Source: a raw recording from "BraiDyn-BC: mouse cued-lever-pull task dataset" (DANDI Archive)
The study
A shared collection from 25 mice trained over 15 sessions to pull a lever for water, made to relate cortex-wide activity to movement and to behavioural change during learning. This is one recording of many, not chosen for what it shows.

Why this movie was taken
It samples training day 7 (67 of 100 trials rewarded that session). An awake, head-fixed, water-restricted male mouse (VGluT1-Cre::Ai162, 117 days old) has GCaMP6s in excitatory neurons, imaged wide-field through intact skull; signals are population calcium, not single cells. Olfactory bulbs are at top, visual cortex at bottom, left hemisphere on the left. Left panel: blue-excited fluorescence, fixed contrast. Right panel: blue minus violet dF/F against each pixel's 25th percentile in the clip, -2.9% (black) to +15.6% (white); some blood-flow signal remains on vessels. The clip covers 0 to 59.4 s in 199 frames, about 0.3 s apart, each averaging 9 raw frames, so faster changes are blurred. Spatial scale is not recorded. Tones (0.2 s): 3.8, 15.4, 45.6, 51.0 s; water: 4.5, 15.8, 51.5 s. The 45.6 s pull was too short for water. Lever pulls also occur between tones; licks are near 4.2, 15.7, 20.9, 45.9 and 51.4 s.

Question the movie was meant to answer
Does activity across dorsal cortex change around tones, pulls, licking, water or other movement, and if so where and when?

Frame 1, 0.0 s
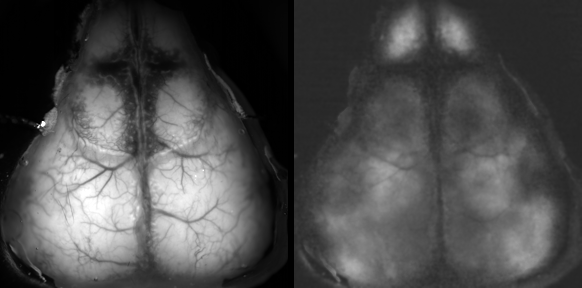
The dorsal cortex of this awake mouse is a set of linked areas: frontal motor cortex behind the olfactory bulbs, limb and trunk somatosensory cortex further back, retrosplenial cortex along the midline and visual cortex at the rear. Excitatory neurons fire, calcium enters, and GCaMP6s brightens, outlasting the spikes by up to a second or so; each patch therefore reports pooled activity of many cell bodies and their processes. From other work, motor and somatosensory areas engage during limb movement and licking, while arousal and movement can drive activity across much of the cortex. The task will test how tones, lever pulls and water recruit these areas in a partly trained animal.

No tone has sounded yet, but the cortex is not silent. Both olfactory bulbs are the most active regions, possibly reflecting sniffing. Somatosensory cortex is raised on both sides, probably around the limb areas, and posterior-lateral cortex, probably visual and neighbouring areas, is also raised, more broadly on the right. Frontal motor and midline retrosplenial cortex are lower. This pattern fits spontaneous activity or an uncued movement, which one frame cannot separate. Vessels remain faintly visible, so small differences along them may be blood flow.

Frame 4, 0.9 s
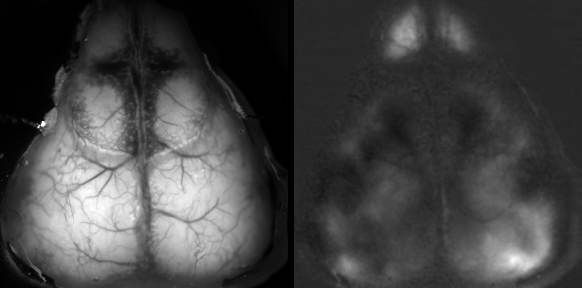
The cortex is splitting into two regimes before any tone: frontal and somatosensory populations are quieting while right visual cortex becomes more active. GCaMP signal falls steadily in frontal motor cortex and in the limb and trunk somatosensory patches of both hemispheres. This roughly one-second decline fits calcium clearing and slow GCaMP6s unbinding after firing dropped, perhaps as an earlier uncued movement or aroused moment ended.

Over the same interval, right posterior cortex concentrates its activity into a bright focus near the rear edge, with an arc along its lateral side, probably parts of primary visual cortex and lateral visual areas. The left side keeps only a small posterior focus. A global arousal change alone would not readily raise one region while the others fall, so this is more likely local spontaneous activity or one-sided visual input; the movie cannot tell which. The olfactory bulbs stay active, the right slightly less. The line along the midline sinus is not a new signal: it fades too, and stands out only because the cortex beside it falls further.

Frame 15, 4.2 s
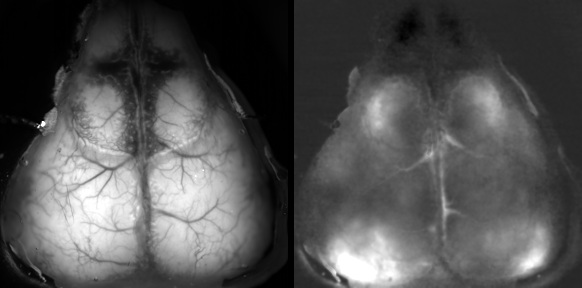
The cortex has moved from spontaneous, region-by-region activity to a widespread rise just after the 3.8 s tone. Water has not yet come, so the rise cannot be a response to reward. The lever pull (from 4.3 s) and first licks (4.2 s) begin within this last frame, so the broad surge seen now could belong to either, or to arousal; the frame before it, already after the tone, shows a frontal increase ahead of both.

Much changed before the tone. Between 1.5 and 2.1 s posterior activity shifted from right to left visual cortex, which argues against steady one-sided visual input. The olfactory bulbs fell below baseline by 3.0 s, perhaps as sniffing changed. By then, paired frontolateral motor patches were active while limb and trunk somatosensory cortex reached a low. The motor rise therefore began about a second before the cue, with no recorded pull or lick and low body movement, which favours anticipation or spontaneous activity over an overt movement.

After the tone these motor patches strengthen from about 5% to 10%, somatosensory cortex recovers and both visual areas brighten. The sinus, its joining veins and the preparation's edges brighten too, so blood-volume change or brain movement probably adds to the broad rise.

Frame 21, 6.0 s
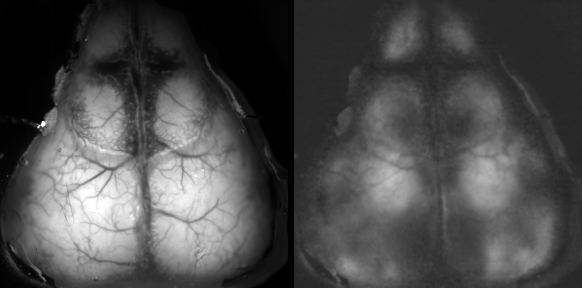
Activity is shifting from visual and frontal motor cortex to somatosensory cortex while the mouse holds the lever and drinks after water arrives at 4.5 s. Visual cortex dims on both sides, mostly between 4.8 and 5.1 s, and frontolateral motor patches fade more slowly. Limb and trunk somatosensory patches, already rising by 4.5 s, become strong on both sides and persist to 6.0 s. Their persistence suggests continued firing, because slow GCaMP decay alone should lower the signal. The recorded pull lasts from 4.3 to 5.3 s, a brief second pull comes at 5.7 s and body movement is about twice its session average, so paw and body feedback is a likely driver. Smaller lateral patches, probably orofacial or whisker somatosensory cortex, rise around 4.8 to 5.4 s and then weaken, which could accompany licking. The somatosensory rise starts too early to credit to water alone.

The olfactory bulbs reach their low around 4.8 to 5.1 s, then rebound above baseline by 6.0 s, perhaps as sniffing resumes. The sinus peaks around that low and fades as they recover, so blood-volume change or brain movement may contribute to both.

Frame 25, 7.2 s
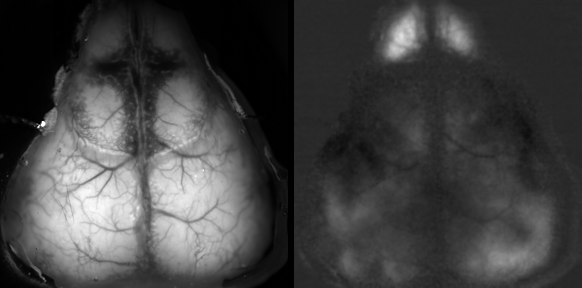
The cortex is leaving its post-reward state: somatosensory and frontolateral motor populations are falling quiet together in both hemispheres. Limb and trunk somatosensory patches, still strong at 6.0 s, fade steadily to near background by 7.2 s. This gradual loss over about a second fits firing that stopped or dropped around 6 s, followed by slow GCaMP6s decay; the last pull was at 5.7 s and body movement has dropped to half its session average, so fading limb feedback is a likely reason. Lateral frontal and orofacial or whisker cortex sinks below baseline, especially on the left; delayed blood-volume change could exaggerate this. A weak medial frontal patch now outlasts the lateral motor zone on each side.

The quieting is not uniform. Right visual cortex strengthens around 6.3 s, then loses about a third of its signal by 7.2 s, keeping an arc along its lateral side, while the left holds weaker posterior patches. The olfactory bulbs keep climbing, possibly with sniffing. This combination resembles the pre-tone pattern at 0.9 s, so the animal may be returning to a similar internal state.

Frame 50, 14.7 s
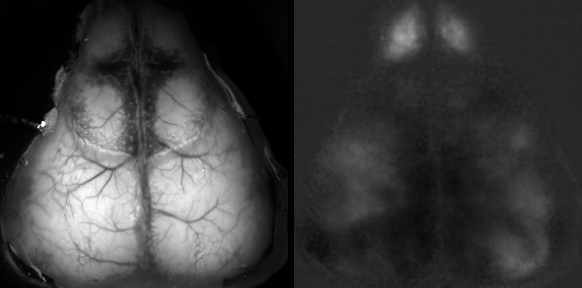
The limb cortex answers two lever pulls the mouse makes without any cue, and visual cortex takes over once it is still. Somatosensory populations are quiet at 8.4 s; uncued pulls at 9.0 and 10.4 s are each followed within about 0.4 s by a separate limb and trunk rise on both sides, at 9.3 and 10.8 s, the second broader and stronger on the left, opposite the right forelimb that works the lever. The sinus flashes with the first pull although no lick is recorded. By 12.3 s limb activity has collapsed, and posterior-lateral, probably whisker, cortex is lowest.

Paired visual foci seen at 12.3 s expand strongly by 13.5 s, joined by faint paired spots just in front, possibly medial higher visual or parietal areas. No pull or lick accompanies this surge, and body movement is only 0.2 of its session average, so overt movement is an unlikely trigger; internal state or visual input could be. Frontal motor cortex stays low, unlike around the first tone. Left visual activity is gone by 14.7 s, while the right keeps a lateral arc and somatosensory cortex partly recovers.

The olfactory bulbs fall below baseline as visual cortex rises, then rebound, as around the first trial. This uncued recurrence weakens a purely tone-driven account of that visual rise; arousal or sniffing changes may contribute.

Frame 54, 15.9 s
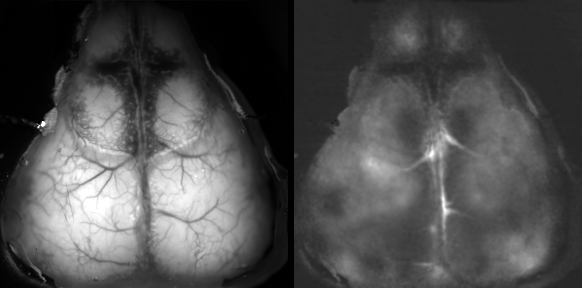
The cortex switches from quiet to widespread activity in the second trial as the mouse pulls the lever. Until 15.3 s, somatosensory populations fade and both visual areas sink below baseline, the left more extensively; the 15.4 s tone falls within this last quiet frame. The right visual drop within about 0.3 s seems fast for GCaMP6s decay alone, so residual blood signal may contribute.

By 15.6 s, as the pull starts, frontolateral motor and somatosensory populations rise together on both sides, visual cortex recovering more patchily. By 15.9 s a left somatosensory focus, probably forelimb cortex opposite the pulling limb, and posterior-lateral visual cortex stand out, the right visual area more strongly. Medial frontal patches stay lower. Unlike the first trial, no clear frontal motor rise precedes the tone. The surge follows the tone by one frame and coincides with the pull (15.6 s) and first licks (15.7 s), which fits movement or a delayed cue response; water at 15.8 s comes at the end of the onset frame and is an unlikely trigger.

The olfactory bulbs dim as before. The sinus, veins and preparation edges brighten too abruptly for a typical neurally driven blood response, so brain movement or a pressure change probably inflates the broad rise.

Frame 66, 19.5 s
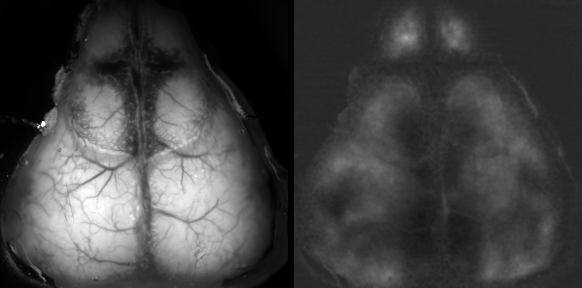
Somatosensory cortex carries the strongest activity through the pull and after the 15.8 s water, then the wider network quiets. The left limb and trunk patch strengthens to a peak around 17.1 s; its right counterpart rises about two thirds as much. The right forelimb holds the lever from 15.6 to 16.8 s, so this asymmetry fits contralateral limb use and its feedback. The sinus and its veins fade by 17.1 s while this patch is still brightening, so vascular change or brain movement alone cannot explain the rise.

Left somatosensory activity drops markedly by 17.7 s, about 0.9 s after release, and both sides fade more slowly to weak levels by 19.5 s, consistent with reduced firing and GCaMP6s decay. Frontolateral motor cortex does not fully quiet: it holds about half its peak to 19.5 s. Right visual cortex is strongest around 16.5 to 17.1 s and outlasts the first limb drop; left visual cortex recovers weakly by 18.6 s.

The olfactory bulbs rebound from a low at 16.2 to 16.5 s, as in trial one, possibly with sniffing. When the sinus briefly brightens again at 18.3 s without tone, water or a recorded pull, they are still active but lose almost half their signal by the next frame, so a loose link between the two remains possible.

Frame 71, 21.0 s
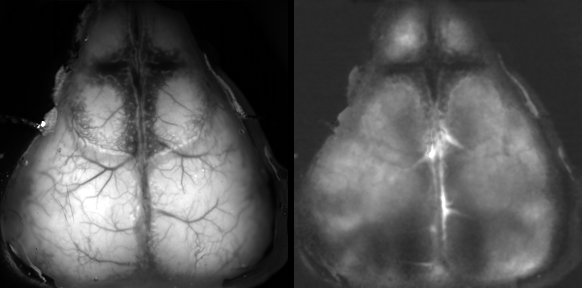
The cortex produces another widespread rise with no tone or water, around a self-initiated lever pull and licking from 20.9 s. A bilateral band from frontolateral motor cortex into probable orofacial somatosensory cortex strengthens first, by 19.8 to 20.1 s, while more medial limb and trunk cortex keeps fading. This band leads the recorded pull and licks by about a second, which fits preparation, although face movements the sensors would miss remain possible.

From 20.4 s, still before the pull, activity spreads through somatosensory cortex on both sides and right posterior-lateral visual cortex, while left visual and medial posterior cortex stay low. This uneven pattern suggests a neural component.

The sinus and its joining veins surge only at 20.7 to 21.0 s, as the pull and licks begin, as in both trials. Neither cue nor reward is therefore needed, and brain movement or a pressure change during behaviour probably inflates the late broad rise. The olfactory bulbs are still as active at 21.0 s as before the surge, whereas in the second trial they had begun to dim by this stage.

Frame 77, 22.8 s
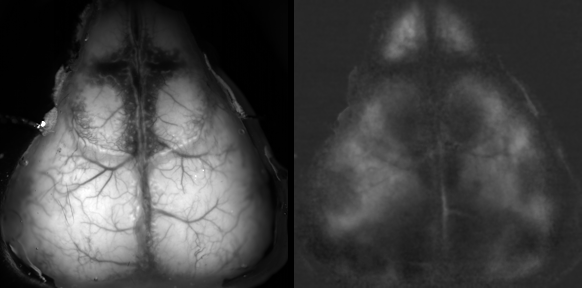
The cortex follows the uncued pull and licks with a later somatosensory phase, then quiets. Limb and trunk populations keep strengthening on both sides after 20.9 s, the left most strongly at about 21.6 to 22.2 s. The sinus and its veins peak at 21.3 s; where they join, the signal falls by a third at 21.6 s while limb cortex still climbs, so vascular change or brain movement alone does not explain the limb pattern, though the midline sinus stays bright to about 21.9 s and may inflate it. The same lag followed water in both trials; its return without water shows that reward is not required, and feedback from the right-forelimb pull, held from 20.9 to 21.6 s, is a plausible driver that also fits the left bias.

Right visual cortex stays active until about 21.9 s, then fades ahead of somatosensory cortex, which declines mainly after 22.2 s. By 22.8 s a weaker lateral band remains, from frontolateral motor through probable orofacial and whisker cortex, while medial frontal and retrosplenial areas are low.

The olfactory bulbs dip by about a third at 21.3 to 21.6 s before rebounding, a smaller version of the dip in the second rewarded trial.

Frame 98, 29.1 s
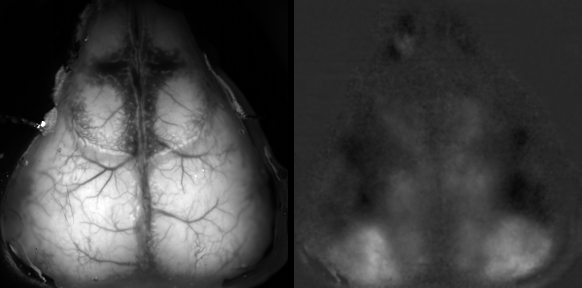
With no tone or water, visual activity precedes and follows a somatosensory bout that starts with an uncued lever pull. By 24.0 s, limb and trunk activity has collapsed while small visual foci appear. These strengthen by 24.9 s, the right one curving around a quieter centre, as posterior-lateral, probably whisker, cortex sinks below baseline.

The mouse pulls at 25.1 to 25.3 s, and within a frame or two limb, trunk and posterior-lateral somatosensory populations re-engage on both sides, clear by 25.5 s; paw and body feedback is the likely driver. The bout outlasts the pull by more than 2 s, so further movement or sustained firing must help maintain it. By 27.0 s, paired medial patches, probably hindlimb or trunk cortex, stand out and outlast the surrounding activity at 28.2 s.

By 29.1 s, both visual areas are strongly active, with weaker activity in medial parietal and retrosplenial cortex, while lateral somatosensory cortex is suppressed. No pull is recorded and body movement is well below average, so this visual state belongs to a still animal. The olfactory bulbs again fall as visual cortex rises, but the sinus stays dim, so a venous surge does not explain this pairing. The bulbs and visual areas are both active at 25.8 s, however, so they are not simply opposed; changing arousal or sniffing remains possible.

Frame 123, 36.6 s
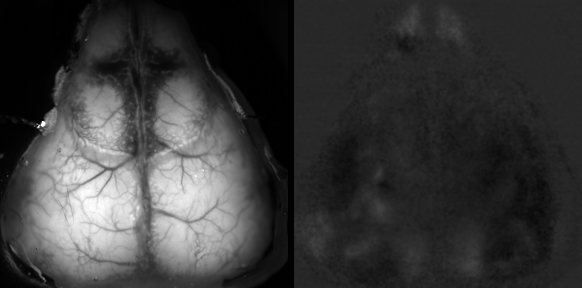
The limb cortex responds to further uncued pulls, then the cortex settles into a quieter, less organised state. The mouse pulls at 29.7 to 30.0 s and again at 30.7 s; the sinus flashes with the first pull, without licking, and by 30.3 s limb and trunk populations are active on both sides while visual activity persists, more strongly on the right. These networks therefore overlap rather than switch cleanly.

By 31.5 s, both olfactory bulbs have surged while the medial somatosensory patches fade, perhaps with sniffing or an odour. The sinus is dark again, arguing against a venous surge as the source. A left lateral focus, probably whisker cortex, and paired medial frontal patches are also active. The bulb signal is nearly gone by 33.0 s, as expected if firing drops and GCaMP6s decays, whereas weak frontal motor patches outlast it.

A pull at 33.8 s brings only a slight limb rise. A modest broad rise at 35.4 s follows another at 35.1 s and is stronger in left limb cortex; it includes a compact left focus, probably posterior parietal or neighbouring somatosensory cortex, that had already appeared by 34.8 s and so is not simply a response to that pull. The rise fades by 36.6 s, with lateral cortex below baseline. No strong visual phase appears in these later frames.

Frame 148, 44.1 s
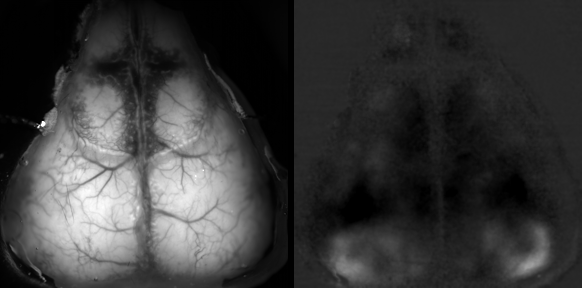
The cortex returns to a strong visual state before the 45.6 s tone, so neither cue nor reward triggers it. At 37.8 s, paired medial frontal and lateral somatosensory patches are weakly active. Uncued pulls at 39.0 and 41.1 s are each followed by a modest limb and trunk rise on both sides, at 39.3 and 41.4 to 41.7 s. Between them, by 40.2 s, lateral, probably orofacial or whisker, cortex is below baseline, and during the second rise right visual cortex is strongly depressed.

By 42.9 to 43.2 s both visual areas are highly active, each brightest around a quieter centre, perhaps dividing primary from lateral visual areas. Frontolateral motor cortex joins them while somatosensory cortex sinks. No pull or lick is recorded and body movement is only about 0.2 of average, so an internal state or preparation fits better than an overt movement. By 44.1 s motor activity has faded and medial frontal and retrosplenial cortex are low; left visual activity fell quickly after 43.2 s, and what remains lies mainly in the lateral arcs, where continued firing or slow GCaMP6s decay could sustain it.

The olfactory bulbs are low during the visual surge, but also at 39.0 s without one, further weakening that pairing.

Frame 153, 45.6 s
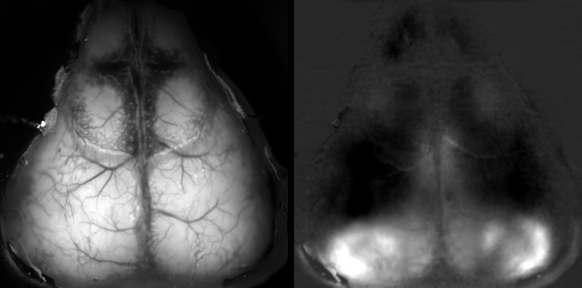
The visual and medial posterior networks fire in two brief bilateral surges, and only the second, at 45.6 s, coincides with the tone. An almost matching surge at 44.4 s, with paired midline patches, probably retrosplenial or medial parietal cortex, needed no cue. With the left visual peak at 43.2 s these make a series about 1.2 s apart, so the surge at the tone may simply be the next pulse. The tone is not required for this pattern, though it could have boosted the last one; the pull that proved too short starts only at 45.9 s and cannot have.

Between surges, visual signal loses about 60% in 0.3 s, and by 45.0 s the right visual centre is below baseline while its lateral arc persists. In cortical neurons of GCaMP6s mice the half-decay is about 0.4 to 0.65 s (PMC4177405), so indicator decay alone is too slow and residual blood signal probably contributes.

Somatosensory cortex stays suppressed, deepening by 45.3 s, as very weak frontolateral motor patches emerge around the tone, perhaps with movement preparation. The olfactory bulbs dim only before the second surge, again loosening their pairing with visual cortex. Small veins brighten during both surges, more clearly at 45.6 s.

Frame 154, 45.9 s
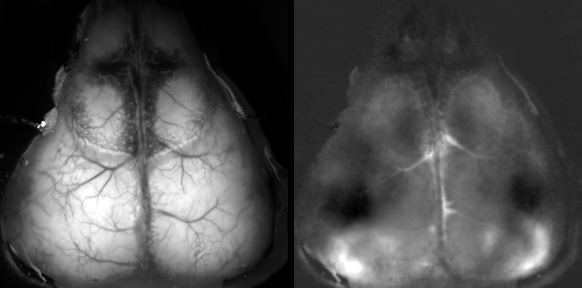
The cortex adds a broad frontal and somatosensory rise to its visual surge as the animal pulls the lever and licks near 45.9 s, although the pull proves too short to earn water. Frontolateral motor cortex strengthens on both sides, from a barely raised level just before. Limb and trunk cortex recovers from below baseline, while posterior-lateral, probably whisker, cortex stays suppressed in both hemispheres. The rise comes one frame after the tone and in the frame where the pull begins, so it fits the movement, licking or a delayed cue response, but its onset does not need reward.

Visual cortex dims only slightly within 0.3 s, mostly centrally, while its lateral arcs persist; unlike the 44.4 s pulse, which had lost most of its signal by this stage, this one is sustained.

The sinus, its joining veins and the preparation's edges brighten sharply, as around earlier pulls and licks with and without water. Brain movement or a pressure change therefore probably inflates the broad recovery and may prop up the visual signal, though the spared lateral patches argue against a uniform artefact. The olfactory bulbs partly recover from their low, rather than dimming with this surge.

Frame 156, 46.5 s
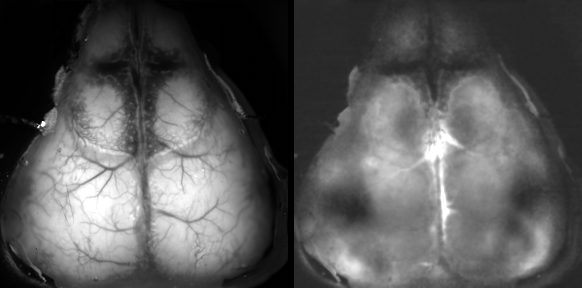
The failed trial still recruits the frontal and somatosensory rise, so reward is not needed for it. Frontolateral motor cortex keeps strengthening on both sides, while medial frontal patches lag. Limb and neighbouring somatosensory cortex rises through 46.2 s and is stronger on the left by 46.5 s, where a compact lateral focus appears, probably forelimb cortex. The right forelimb is holding the lever (45.9 to 46.8 s), so limb feedback could drive this focus; its shape and one-sidedness do not follow the veins, favouring a neural component.

Visual activity holds in the lateral arcs until 46.2 s, then falls on both sides, consistent with reduced firing and GCaMP6s decay. Posterior-lateral, probably whisker, cortex begins to recover but stays low, especially on the left.

The sinus brightens further by 46.2 s and remains high, so brain movement or blood-volume change probably still inflates the broad rise. The olfactory bulbs climb above their low by 46.5 s with the sinus still bright. They dimmed at this stage in the second rewarded trial, but here they started low, so the difference may reflect where they began rather than the missing water.

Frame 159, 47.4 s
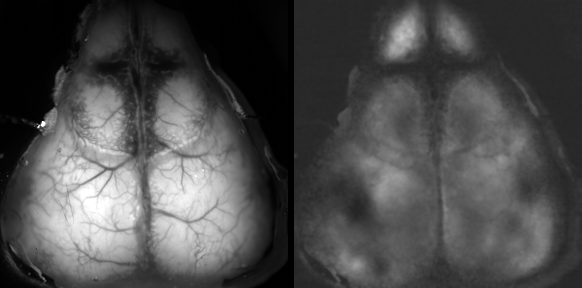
The failed trial ends with a strong somatosensory response on both sides, larger on the left, after which the cortex begins to quiet and the olfactory bulbs surge. By 46.8 s the left lateral focus is at its strongest and a broader patch, probably limb cortex, has risen behind and medial to it. The right side reaches about three quarters of the left. The sinus confluence loses half its brightness over the same 0.3 s, so venous change or brain movement cannot explain this patch. Feedback from the right forelimb, which releases the lever at 46.8 s, is plausible. The patch holds at 47.1 s and is fading by 47.4 s, about 0.6 s after release. Its size is within the range of the two earlier rewarded trials, and its earlier fading relative to the tone can be put down to when the pull ended, so nothing here requires an effect of missing reward.

Frontolateral motor cortex declines steadily on both sides, while visual activity fades but is still clear, especially in the lateral parts, consistent with reduced firing and GCaMP6s decay. Probable whisker cortex stays low relative to its neighbours, especially on the left. The bulbs climb through 47.4 s, perhaps with sniffing; their post-trial rise therefore does not require water.

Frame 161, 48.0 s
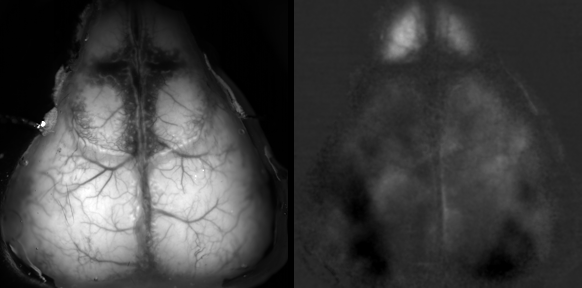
The cortex drops into a deep post-trial low in which visual areas shut down fastest, while the olfactory bulbs stay active. Visual signal, still clear at 47.4 s, falls to below baseline on both sides by 48.0 s; the central parts go first, by 47.7 s, and the right lateral arc follows. The central drop is fast for GCaMP6s decay alone; lower firing probably combines with delayed blood-volume change after the earlier surges. Probable whisker cortex on the left sinks further, forming a dark band that continues into visual cortex.

The left limb patch fades more gradually and is still above baseline at 48.0 s, consistent with firing that has mostly stopped and calcium signal decaying after the lever was released at 46.8 s. Frontolateral motor cortex also quiets, leaving weak activity mainly on the right, along with lateral somatosensory cortex. The bulbs remain bright, the right weakening slightly, which argues against a uniform loss of signal and fits continued sniffing. No tone, water, pull or listed lick accompanies this low.

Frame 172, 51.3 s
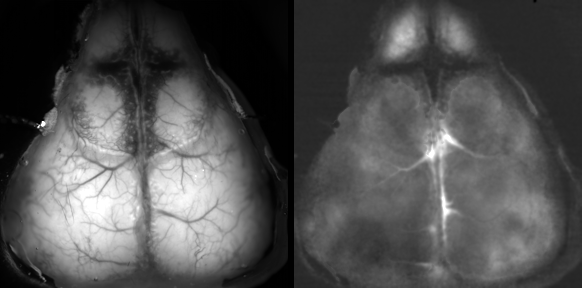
Visual and probable whisker cortex pass through a deep low and then reactivate before the third rewarded trial, with neural recruitment apparently starting ahead of the 51.0 s tone. The low is deepest near 48.6 s, when these areas are far below baseline on both sides; frontal and limb cortex are merely quiet. Recovery is patchy: a left posterior visual strip is active by 49.2 s, and a right lateral focus with a tail running backward, probably orofacial and whisker cortex, is clear at 49.8 to 50.1 s.

By 50.7 s, lateral somatosensory, frontolateral motor and posterior-lateral visual populations rise on both sides, more strongly on the right. The sinus is still dark and no pull or lick is recorded yet, so neither venous change nor an overt lever movement explains this onset; anticipation, rising arousal or whisker and face movement could. The frame containing the tone, at 51.0 s, brings no general further rise, and frontal activity even slips. The cortex surges only at 51.3 s, with the pull and first licks, when the sinus and its veins also brighten and probably inflate the broader rise.

The olfactory bulbs collapse after 48.0 s, reaching baseline by 49.2 s, then rebound by 50.7 s and are still bright at 51.3 s.

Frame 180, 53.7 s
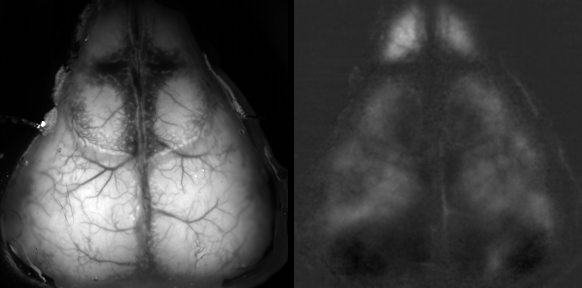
Limb and trunk somatosensory cortex dominates during and after the pull and the 51.5 s water, then the network quiets, as in both earlier rewarded trials. These populations rise on both sides by 52.2 s and the left peaks around 52.5 s, which again fits feedback from the right forelimb, on the lever from 51.3 to 52.2 s, or posture. The sinus peaks at 51.6 s and falls as these patches strengthen, so venous change or brain movement cannot explain them. By 53.7 s they have faded gradually, consistent with reduced firing and GCaMP6s decay. Weak frontolateral motor activity and posterior-lateral bands, probably whisker or neighbouring cortex, outlast much of the limb response.

Visual cortex rises only briefly on the right with the sinus surge at 51.6 s, then is mostly low, except for a right posterior focus that stays active to about 52.8 s. By 53.7 s both visual areas have centres below baseline.

The olfactory bulbs collapse by 52.2 s and rebound by 52.8 s. In all three rewarded trials the bulbs are low about 1 s after the tone, but in the first they were already low before it, so a fresh dip is seen in only two. Interrupted sniffing during drinking is possible, but the 20.9 s pull and licks brought a smaller dip without water, and brain movement may contribute.

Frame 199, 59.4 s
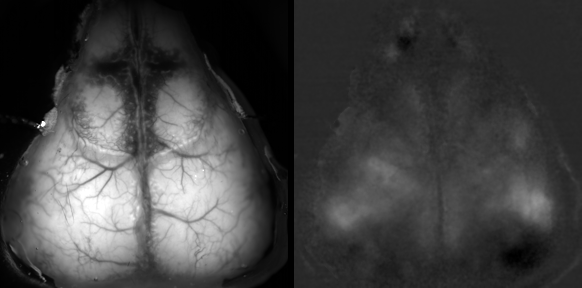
Somatosensory populations re-engage after each of the mouse's last uncued pulls, with no tone, water or listed lick, so these bouts need neither cue nor reward. Limb and trunk cortex is nearly quiet at 54.6 s; a pull at 55.4 to 55.6 s is followed by a bilateral rise that peaks by 55.8 s and is broader and stronger on the right by 56.4 s. It fades by 57.3 s, and a second pull at 57.5 to 57.8 s brings it back more strongly on the left, peaking at 58.2 s. The sinus stays dim throughout, favouring a neural source. The lever is worked by the right forelimb, so the changing side shows that contralateral pull feedback is not the whole story; the other paw or posture shifts could contribute. Limb activity has waned by 59.1 s and starts up again at 59.4 s, just after another pull at 59.3 s, while paired posterior-lateral foci, probably whisker cortex, persist.

Visual cortex is mostly low during the first bout and remains deeply low on the right at the end. The right posterior visual focus brightens again modestly at 54.3 to 54.6 s.

The olfactory bulbs surge at 58.5 s and collapse by 59.4 s, so this drop does not require drinking; changing sniffing is possible.

